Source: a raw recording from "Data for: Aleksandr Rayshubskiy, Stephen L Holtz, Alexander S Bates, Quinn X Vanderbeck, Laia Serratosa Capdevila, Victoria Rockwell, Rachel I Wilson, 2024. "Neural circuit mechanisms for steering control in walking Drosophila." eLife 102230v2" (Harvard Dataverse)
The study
The deposit holds 177 two-photon trials of 60.5 s from the central complex of living Drosophila, four experimental and four control flies. File labels suggest GCaMP6f in E-PG compass neurons and the ATP-gated channel P2X2 in P-EN1 neurons, with pump puffs (presumably ATP) meant to activate P-EN1; controls lack the P-EN1 driver. All this is inferred.

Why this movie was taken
It is one trial of that collection, not chosen for what it shows. The fly is inferred to be tethered on a ball; walking is not shown. Top: green is inferred GCaMP6f, magenta the red detector (source unknown). Bottom: green dF/F of the same field, black-red-yellow-white for 0 to 3.4, relative to each pixel's 20th percentile. 250 frames, 0.2421 s each, 0 to 60.5 s. Inferred puffs at 6.6, 19.5, 32.7 and 57.1 s; substance, dose and site are not recorded. Each frame averages 3 volumes of 16 planes (nominal step 4 µm), so depths overlap. It is smoothed and not motion-corrected, so brain movement can change dF/F. The neuropil is not named (possibly the ellipsoid body seen obliquely) and may extend out of the field; orientation and pixel size are unknown.

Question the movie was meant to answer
Does the green signal change in level or position over the trial, and does any change relate in time to the puffs?

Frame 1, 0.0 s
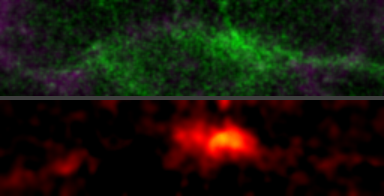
The neuropil appears to belong to the fly's compass circuit, with GCaMP6f presumably reporting calcium in E-PG neurons. In other work, E-PG dendrites tile the ellipsoid body in wedges, and their calcium forms one "bump" whose position tracks heading (PMC5440168). E-PGs excite P-EN neurons in the protocerebral bridge; P-ENs add turning-velocity input and project back to the ellipsoid body displaced clockwise or counterclockwise, depending on their side of the bridge, so unequal left and right P-EN activity rotates the bump. Broad inhibition is thought to keep it single. If P2X2 is in P-EN1 and the puffs carry ATP, each would depolarize P-EN1 cells and test whether driving this pathway displaces the bump.

Now, 6.6 s before the first inferred puff, one dominant calcium focus appears: one flank of the arch's crest reaches a dF/F of roughly 2, with a weaker shoulder extending across the crest, while the rest stays near its own baseline. That could be a compass bump present without stimulation. Dim GCaMP6f elsewhere suggests quieter neurites rather than missing ones. However, this opening frame may sample a slightly different depth as scanning begins, which could brighten or dim parts of the arch without any calcium change, and one frame cannot show whether the focus is real, stable or turning.

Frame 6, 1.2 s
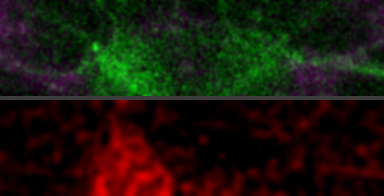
The E-PG population's calcium moves to a new place without a puff, the first being more than 5 s away. Weak activity appears along the lower margin at 0.5 s, spans it from flank to flank at 1.0 s, and concentrates in the second flank by 1.2 s at a dF/F of roughly 1. The dark central hole and lit lower margin suggest that the neurites form most of a ring, with only its lowest rim cropped, so this order is what a bump rotating around the lower arc would produce. P-EN input during a turn, or spontaneous drift, could drive it. The signal is weak, so a jump with broad onset remains possible.

The opening crest focus falls to a faint remnant by 0.2 s and is gone by 0.5 s. That collapse coincides with a displacement of the surrounding, non-E-PG tissue, after which the anatomy is steady. A depth change at the start of scanning is therefore a likely contributor, and my earlier bump reading was too confident. The later rise, with anatomy unchanged, is better evidence for neural activity.

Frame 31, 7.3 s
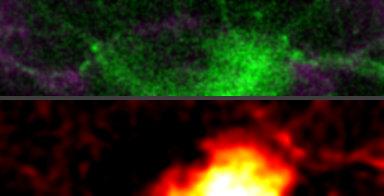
The E-PG population switches from near silence to one strong calcium focus just after the first inferred puff. Before it, the second flank dips at 1.7 to 1.9 s, strengthens to a dF/F near 1.5 at 2.7 s, and drops abruptly by 3.1 s, when faint activity appears in the opposite flank. A weak return to the second flank at 3.9 to 4.1 s fades, and both flanks and the lower arc stay near baseline from about 4.6 to 6.5 s. With most of the ring in view, the bump probably weakened rather than hid.

The first flank begins to rise at its lower edge by 6.8 s, reaches about 2.6 at 7.0 s and exceeds 3 by 7.3 s, where the focus is cut off. The surrounding tissue does not move, so this is neural. An onset within about 0.4 s of the puff fits ATP opening P2X2 in P-EN1, whose ellipsoid-body output excites E-PGs. Recurrent excitation could sharpen that drive, and broad inhibition could explain the floor-level signal at the crest and second flank. A single response cannot exclude a spontaneous bump or a pressure effect.

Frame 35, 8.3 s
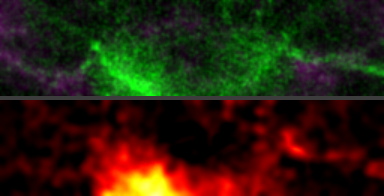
The E-PG population moves its calcium focus from the first flank toward the second through the lower arc, about 1.2 to 1.7 s after the puff. The first flank stays above a dF/F of 3 through 7.8 s. At 8.0 s the lower arc between the flanks reaches its own maximum, near 2.9, with the first flank still about as strong at its lower edge and the second rising past 2. By 8.3 s the second flank leads at 2.6 and the body of the first is quiet. The flanks and the arc joining them thus peak in sequence, which favours a bump rotating through neighbouring E-PGs over a winner-take-all switch between distant sites. The two shallow peaks at 8.0 s probably reflect lingering indicator signal and averaging.

The old flank drops about as fast as GCaMP6f can decay, so those cells largely stopped firing. P-EN1 output, which is shifted around the ring, could drive the rotation, or the fly could be turning; neither is measured. The neurites beside the first flank brighten until 7.8 s and then fade, as expected for processes of the E-PGs active there.

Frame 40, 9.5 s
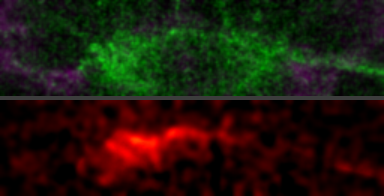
The E-PG calcium focus continues around the ring, then weakens sharply. From 8.3 to 9.0 s it climbs from the lower margin into the body of the second flank, peaking near a dF/F of 3 at 8.7 s. By 9.2 s it has halved to about 1.5, and by 9.5 s a weaker band reaches from the upper flank along the crest. Since 7.8 s the activity's centre has advanced steadily through nearly half the ring in about 1.7 s, which supports bump rotation.

P-EN input shifted around the ring could recruit successive E-PGs while inhibition quiets those behind. The decline, 2.4 to 2.9 s after the puff, could mean P-EN1 drive is waning, but a spontaneous turn or weakening bump would also fit. The crest also reads weakly in this view, so part of the fall may come with the bump's arrival there.

In the bundle of processes beside the first flank, the strand that was bright with that flank has gone dim, while a neighbouring strand has brightened together with the second flank and stays up through 9.2 s. The bundle therefore probably carries E-PG processes from more than one sector of the ring.

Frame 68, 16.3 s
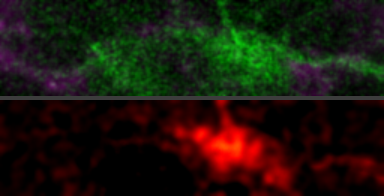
The E-PG population rebuilds its calcium focus on the second flank, loses and partly regains it several times, then forms one on the opposite side without a new puff. The focus returns between the upper flank and crest at 9.7 s, reaches a dF/F above 2 through 10.9 s, and is nearly quiet at 11.7 s. It recovers to roughly 1.7 at 12.9 s, dips at 13.8 s, returns to about 1.3 at 14.5 s and fades by 15.1 s. The decline I linked to waning P-EN1 drive was therefore only temporary. The bump may be changing strength, but the surrounding tissue is slightly displaced at 11.4 s and from 14.8 to 15.3 s, so brain movement could deepen those dips.

By 16.3 s, with the tissue back in place, the first flank's upper part and adjoining crest reach about 1.5, while the old flank sits at its floor, consistent with broad inhibition. This is nearly 10 s after the puff, so ordinary heading input or drift is likelier than direct ATP drive. The route is not resolved.

The lateral strand that follows the second flank is bright from 10.2 to 10.9 s and dims with it, supporting axons from that sector, perhaps bound for the gall. A fine neurite above the new focus now brightens with it.

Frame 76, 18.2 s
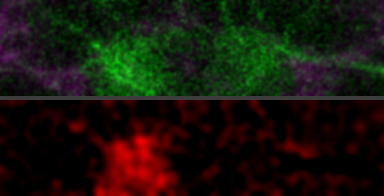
The E-PG population moves its calcium focus between flanks more than once in under 2 s, with no puff. The first flank and crest strengthen to a dF/F near 1.8 at 16.5 s, then fall quiet by 17.0 s as the second flank rises weakly. Activity is diffuse at 17.3 s, returns to the first flank and crest at 17.5 s, and spans the crest as a weak band at 18.0 s. By 18.2 s the second flank holds it at about 1.2 and the first is quiet.

That crest-spanning band suggests rotation through neighbouring E-PGs, perhaps driven by P-EN turning signals if the fly is swinging back and forth; competition between two weak sites could look similar. The crest and the neurite above it fade in raw GCaMP6f during second-flank phases, so brain movement may exaggerate the alternation, although the second flank itself clearly brightens.

Such handoffs without a puff weaken my case that P-EN1 drive caused the 8 s shift, and leave an unstable baseline before the 19.5 s puff.

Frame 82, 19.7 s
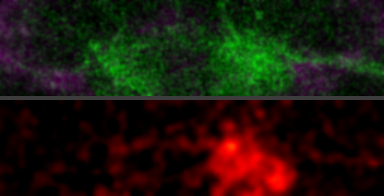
The E-PG population goes quiet, then ignites in the first flank at almost the same moment as the second inferred puff. The second flank's focus decays from a dF/F near 1 at 18.2 s to scattered remnants by 19.0 s, so its loss precedes the puff and needs another cause. The surrounding tissue shifts briefly around 18.7 s, so brain movement may exaggerate that fading. Only weak patches remain at 19.2 and 19.4 s, when the anatomy is largely back in place; by 19.7 s most of the first flank has risen to 1.1 to 1.4.

Raw GCaMP6f brightens across that flank and along the neurite above it while the outline stays similar, so neural activity is more likely than movement. Two puffs have now been followed by activity on this side, strengthening the case for P-EN1 exciting E-PGs there, and the quiet start gives a cleaner comparison than I expected. ATP would have to act within about 0.1 to 0.3 s, a short but plausible delay that resembles the first response. Yet this flank also activated without a puff at 16.3 and 17.5 s, so coincidence remains possible.

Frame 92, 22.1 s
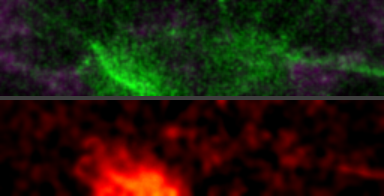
The E-PG population repeats its first puff response: the first flank surges, then the second takes over. The first flank exceeds a dF/F of 3 by 20.2 s and stays there along the lower margin through 20.9 s, while the crest and second flank sit at their floor, consistent with broad inhibition. Same site and similar strength, and far more of the ring's total calcium than any activity between puffs, make P-EN1 drive more convincing than coincidence, though pressure remains untested.

The focus withdraws upward into the flank by 21.4 s, moving away from its later destination. By 21.6 s that flank has dropped to about 1.3 while the second rises separately at its lower edge to about 1.7; the second reaches about 2 at 21.9 s, with the first quiet. Two sites without a travelling peak suggest competition here, unlike the continuous path after the first puff, though fast rotation could blur similarly. The surrounding tissue stays still, so the abrupt exchange is not explained by a depth shift.

Within the lateral bundle, one strand is bright with the first flank through 21.4 s and then fades, while its neighbour rises with the second, as axons from two sectors would.

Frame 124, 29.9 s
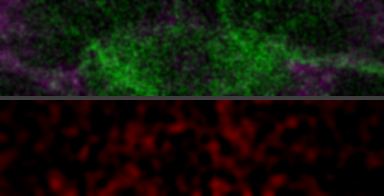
The E-PG population carries its calcium focus up the second flank, holds it for several seconds, then loses it, rebuilds it and falls nearly silent. The focus spreads from the lower margin at 22.1 s into the flank's body, reaching a dF/F near 2.9 at 22.8 s and still above 2 at 23.3 s, much as after the first puff, though later. A fixed ATP response would not predict that difference.

It weakens to about 1.1 at 24.8 s and is almost gone by 26.0 s, but recovers within a second to about 2.2 at 26.7 s, more than 7 s after the puff. It then slips toward the lower margin at about 1.3 by 27.2 s, fades, and vanishes by 28.7 s. The rebound probably reflects recurrent excitation or renewed self-motion input. In other work, bump amplitude varies with turning speed, and the bump weakens when P-EN output is blocked (PMC5440168), so the silences may mark slow or paused walking.

The far flank sits near its floor while the focus is strong, and shows faint signal once it is lost, including a weak patch at 29.1 to 29.6 s, consistent with inhibition driven by the bump. Both flanks are quiet at 29.9 s, 2.8 s before the next puff.

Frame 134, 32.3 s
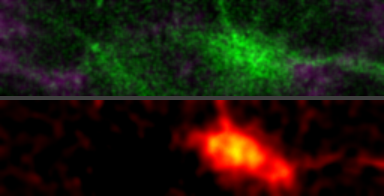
The E-PG population carries a weak calcium focus across the crest, then amplifies it in the first flank before the third inferred puff. Activity gathers faintly in the second flank at 30.4 s, at the crest by 30.6 s, and across the crest into the first flank by 31.1 s. This visible route fits bump rotation through neighbouring E-PGs, perhaps driven by P-EN turning signals.

The first flank holds about 1 through 31.8 s, then jumps to roughly 2.3 by 32.3 s. Raw GCaMP6f brightens in the flank and the neurite above it with little anatomical shift, so this is probably neural. Recurrent excitation could produce the surge, perhaps as the fly resumes walking, while broad inhibition would explain the opposite flank's floor.

This rise precedes the 32.7 s puff by 0.4 s, so unless that time is wrong, ATP did not cause it. It weakens my 22.1 s case against coincidence, though those responses were stronger and centred at the lower margin.

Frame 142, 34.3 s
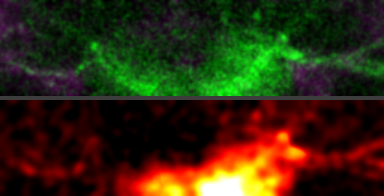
The E-PG population responds to the third puff with a surge separate from the activity already under way. The first flank's focus has nearly stopped growing by 32.6 s, at a dF/F near 2.3 in its upper part. It climbs again in the frame that contains the puff, and by 33.0 s, about 0.3 s after it, exceeds 3 and has expanded to the lower margin, where it stays through 34.0 s. That second step, matching the earlier two responses in site and strength, restores much of the case for P-EN1 exciting E-PGs that I weakened at 32.3 s; pressure remains untested.

The active zone then spreads along the lower margin until, at 34.3 s, the lower arc is at its maximum and the second flank's lower edge reaches about 1.9, while the first flank weakens. The continuous bridge between them favours bump rotation through neighbouring E-PGs, perhaps by shifted P-EN input, over the competition I suggested at 22.1 s.

The neurite above the first flank fades while a different strand beside its lateral process brightens. With the surrounding tissue steady, this is best read as the bump leaving the E-PGs of the upper flank and engaging those of the lower arc.

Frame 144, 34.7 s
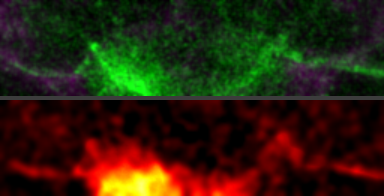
The E-PG population completes the handoff: the second flank now holds the calcium focus about 2 s after the third puff. At 34.5 s both flanks are still active at a dF/F of roughly 2 to 3, with signal joining them along the lower arc. By 34.7 s the second reaches about 2.6 and the body of the first is below 1, apart from a remnant at its lower margin. Raw GCaMP6f switches too while the anatomy stays put, so this is neural.

All three puffs have now been followed by a first-flank surge and a shift to this flank within about 1.7 to 2.4 s, which favours a puff-linked sequence, probably through P-EN1.

The first flank, the lower arc and then the second flank reach their maxima in that order, and the activity's centre has advanced about 100 degrees around the ring in the last second or so. That repeats the path after the first puff and favours rotation over competition; the shallow dip between peaks is expected from lingering indicator signal.

In the lateral bundle, the strand tied to the first flank has gone dark while its neighbour brightens with the second, supporting axons from different parts of the ring running together.

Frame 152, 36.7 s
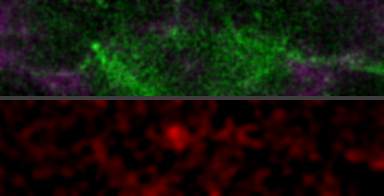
The E-PG population strengthens its second-flank focus, swings it briefly back toward the lower arc, returns it, then largely loses it about 4 s after the third puff. At 35.0 to 35.2 s activity fills the flank's body at a dF/F near 3, a climb seen after all three puffs. The opposite flank sits at its floor, as broad inhibition would predict.

At 35.5 s the flank falls to under 2 while the lower arc strengthens and weak signal appears in the first flank's lower part. By 36.0 to 36.2 s the second flank recovers to about 2.3, and by 36.7 s it is nearly gone. The first dip is therefore largely a shift of position within view, such as a brief reversal of the bump's rotation, whereas the later loss is a real weakening. Waning P-EN1 drive or a change in the fly's turning could cause it. The bump's duration differs between puffs, so a fixed ATP time course is unlikely to set it alone.

A faint crest patch remains at 36.4 to 36.7 s, too weak to call a relocated bump. The lateral strand linked to the second flank stays bright from 34.7 to 36.2 s and fades by 36.7 s, following that flank.

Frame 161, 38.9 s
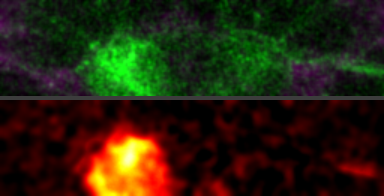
The E-PG population fluctuates weakly, then concentrates its calcium in the second flank 6.2 s after the last puff. Faint activity shows in the first flank at 36.9 s, in the second flank with a trace across the crest at 37.4 s, and in the second flank at a dF/F near 1 by 37.9 s. It disperses again by 38.1 s. Then, between 38.4 and 38.9 s, most of the second flank rises to about 2, peaking near 3, while the first stays near its floor.

Raw GCaMP6f brightens strongly with the flanks still in place, so this is neural. Recurrent excitation probably amplified a weak seed while broad inhibition suppressed its competitors, perhaps as the fly resumed walking. Late P-EN1 drive is possible but less likely.

A local dF/F near 3 without a fresh puff shows that peak strength alone does not mark an ATP response, which weakens my 22.1 s argument. This focus is narrower, though: across the visible ring its calcium totals only about half that of the three puff responses. Their prompt first-flank onset remains the better support.

The lateral strand that accompanied this flank after earlier puffs brightens with it again, so it probably carries axons of E-PGs in this sector.

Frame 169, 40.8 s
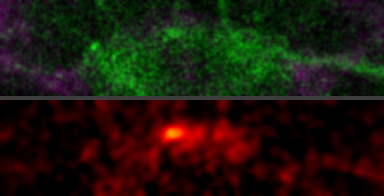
The E-PG population cannot sustain its strong second-flank focus, and activity shifts to the crest and becomes weak without a new puff. The flank holds a dF/F of about 3 through 39.1 s, then drops to about 1 by 39.6 s, so most of those cells probably stopped firing abruptly. As it falls, activity moves into the upper flank and along the crest toward the first flank, which had sat at its floor.

The second flank partly recovers to about 1.7 at 40.1 s, so recurrent excitation may have briefly rebuilt it before it faded again. By 40.8 s activity is strongest at the crest, with a local dF/F near 1.7, and reaches the inner first flank. Twice, then, loss of the flank is matched by a gain at the crest, which favours a bump rotating there and back over a simple collapse. The surrounding tissue is steady, so a depth shift is a poor explanation. The crest is thin and dim in this view, so a bump there could also look weaker than it is.

The lateral strand linked to the second flank fades after that flank collapses, modestly supporting axons from its E-PGs.

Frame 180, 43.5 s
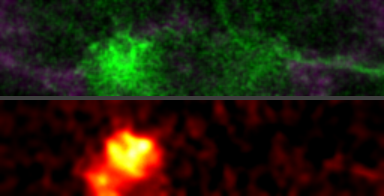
The E-PG population keeps weak activity along the crest for about 2 s, then condenses it into the second flank, 10.5 to 10.8 s after the last puff. The bright crest spot fades by 41.3 s. From then to 43.0 s, calcium stays near or below a dF/F of 1, strongest along the crest with fluctuating extensions into both flanks. No peak travels steadily along it, so either the bump lingers near the crest, where it reads weakly, or the network is poorly focused.

At 43.2 s, within one frame, the second flank's upper body jumps to about 3, and by 43.5 s activity extends down to its lower margin while the lower arc and first flank stay at their floor. Raw GCaMP6f brightens strongly with the outline little changed, so this is mainly neural. Recurrent excitation probably amplified one site while broad inhibition cleared the rest, perhaps as the fly resumed walking or turning.

This repeats the unprompted surge at 38.9 s, so strong activity in this flank needs no recent ATP drive of P-EN1; the cells' ordinary turning signals could still contribute. The strand linked to this flank brightens only modestly, leaving that link uncertain.

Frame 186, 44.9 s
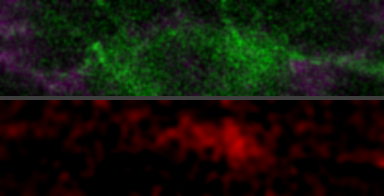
The E-PG population again loses its strong second-flank focus, leaving weaker calcium that ends up on the other side of the arch, about 12 s after the last puff. The flank falls from a dF/F near 3 at 43.5 s to under 2 at 44.0 s, about 1.3 at 44.2 s and near its floor by 44.7 s. Most of those cells probably stopped firing early in that decline.

As the flank fades, weak signal reaches onto the crest at 44.2 s and is brightest there at 44.5 s; by 44.9 s a band near 0.8 runs from the crest into the inner first flank. This order favours bump rotation across the crest. No full-strength peak travels, so a collapsed bump re-forming elsewhere is also possible, though the crest reads weakly in this view. The surrounding tissue stays in place, so a depth shift is unlikely to create the sequence.

The lateral strand linked to the second flank is brightest at 43.7 s and fades with that flank by 44.5 s, modestly strengthening the axon link I left uncertain.

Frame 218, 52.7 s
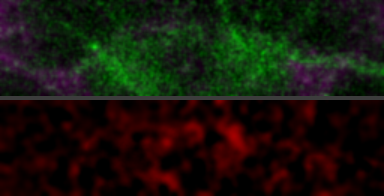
The E-PG population shifts weak activity from the first flank to the crest, briefly concentrates it in the second flank, then disperses it, all without a puff. Calcium in the first flank and crest reaches a dF/F of about 1.3 at 45.9 s, persists mainly at the crest through 48.6 s, and appears faintly in the second flank by 48.8 s. That order favours rotation through neighbouring E-PGs, though the peaks are weak. The neurite above the first flank fades as activity leaves that flank.

After a near-silent 50.1 s, the second flank reaches about 1.6 at 51.3 to 51.5 s while the opposite flank sits at its floor, as recurrent excitation with broad inhibition would predict. Raw GCaMP6f brightens strongly there with the anatomy steady, so this is neural. By 52.7 s only diffuse signal near 0.7 remains.

This surge comes 18.6 to 18.8 s after the last puff, so direct ATP drive of P-EN1 is unlikely. The lateral strand shows no matching rise, so it probably carries only some of this flank's E-PGs, or needs stronger activity to show.

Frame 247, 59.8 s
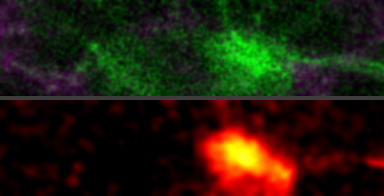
The E-PG population again concentrates strong activity promptly after a puff, but this time the focus starts in the lower arc and ends in the first flank. Beforehand, weak activity alternates: second flank at 53.2 s, first flank and crest at 54.2 to 54.7 s, second flank again near 1.5 at 55.2 s, fading by 55.4 s. Only weak signal remains at 57.3 s, 0.2 s after the puff.

By 57.6 s calcium has ignited in the lower arc, slightly toward the second flank, at a dF/F near 2. It exceeds 3 at 57.8 to 58.1 s, with the crest at its floor, and no separate first-flank surge comes first. It eases to about 2 at 58.6 s and about 1 at 59.0 s, then shifts into the first flank, whose body reaches 2.5 by 59.8 s as the second goes quiet. The prompt onset again fits P-EN1 exciting E-PGs. The later movement runs opposite to the earlier handoffs and could be rotation of a weakened bump that recovers, driven by turning input or P-EN1.

Both site and direction thus break the fixed sequence I favoured at 34.7 s; the bump's starting position or turning input may set the outcome. Fine strands beside both flanks brighten with the lower arc and fade with it, as its E-PG axons would.

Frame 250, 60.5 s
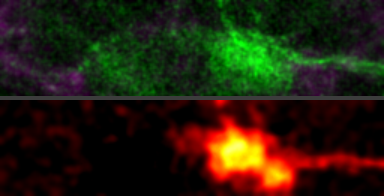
The E-PG population holds its calcium focus in the first flank through the end of the trial, 3.4 s after the fourth puff. The flank's body rises from a dF/F near 2.5 to above 3 at 60.0 s, then eases to about 2.7, while the second flank stays at its floor. Recurrent excitation with broad inhibition could hold it there. After the earlier puffs the second flank was active at this delay, so puff timing alone does not set bump position. Faint crest signal at 60.5 s is too weak to call rotation.

The lateral strand that followed this flank before brightens with it again, as does the neurite above, while the strands tied to the second flank and lower arc stay dim. That selectivity suggests that E-PG processes from different ring sectors run side by side.

Overall, level and position change repeatedly. All four puffs are followed within about half a second by rising activity, and the whole visible ring then reaches higher calcium than in any unprompted episode, plausibly through P-EN1. Equally bright local foci still arise without a puff, so the puff link rests on timing and total response, not on peak brightness.

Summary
E-PG neurons are thought to form a ring network in which recurrent excitation and broad inhibition sustain one activity bump, while shifted P-EN input rotates it. Here GCaMP6f, presumably in E-PGs, fills a ring seen obliquely, with most of its lower arc in view, and usually shows one calcium focus or weak activity. Without a puff, activity alternates between flanks from 16.3 to 18.2 s. After the first three puffs (6.6, 19.5, 32.7 s), the first flank surges above a dF/F of 3 (7.3, 20.2, 33.0 s), then the second takes over (8.3, 21.9, 34.7 s). After the first and third, the focus travels continuously through the lower arc; after the second it jumps. After the fourth (57.1 s), the lower arc ignites by 57.6 s, peaks at 58.1 s, and the focus moves the other way, into the first flank, by 59.8 s. Strong local activity also arises unprompted, in the first flank at 32.3 s and the second at 26.7, 38.9, 43.2 and 51.5 s. Foci often form while the opposite flank sits at its floor, consistent with broad inhibition, though that was not measured. The focus in the very first frame coincides with displaced anatomy and may not be neural.

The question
Yes for change, partly for its link to the puffs. The E-PG signal clearly changes in level and position: the first flank leads at 16.3 and 32.3 s, the crest at 40.8 s, and the first flank again at 60.5 s. All four puffs are followed within about 0.5 s by rising activity, and calcium across the visible ring then reaches higher levels than in any unprompted episode (0.65 to 1.15, against at most 0.54). The first three share a first-flank surge and handoff, and another trial of this fly shows a similar first-flank surge after a puff. This supports a puff effect, plausibly through P-EN1. However, in one control fly without the P-EN1 driver, strong surges recurred with no consistent relation to puffs, so surges alone prove little. The first flank was already active before the third puff, the fourth outcome differed, puff times are inferred and walking is missing, so the cause is not proven.

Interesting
1. E-PG activity changed flanks about 1.7 to 2.4 s after each of the first three puffs. After two of them it passed through the lower arc in order, which favours rotation; after the second it looked more like competition, and after the fourth the direction reversed. The paths are clear, their drive is not. Recording walking, with vehicle puffs and puffs at known bump positions, could show whether starting position or turning sets the direction.

2. The second flank repeatedly surged and collapsed without a puff (26.7 to 28.7, 38.9 to 39.6, 43.2 to 44.7, 51.5 to 52.7 s). After 38.9 and 43.5 s, the loss was followed by weak crest activity. The bump may fail with walking state, or pass to the crest, which is thin and dim in this view. I am fairly sure of the calcium changes, not their cause. Imaging the ring face-on with walking recorded would test this.

3. The process lateral to the first flank is a bundle of at least three strands. One brightens with the first flank (33.0, 60.0 s), one with the second (8.7, 35.0, 38.9 s) and one with the lower arc (33.5, 57.8 s). They are probably E-PG axons from different ring sectors running side by side, perhaps to the gall. Confidence is fair for the separate activity and low for the destination, and the 51.5 s surge had no matching strand. Sparse labelling would identify the cells.

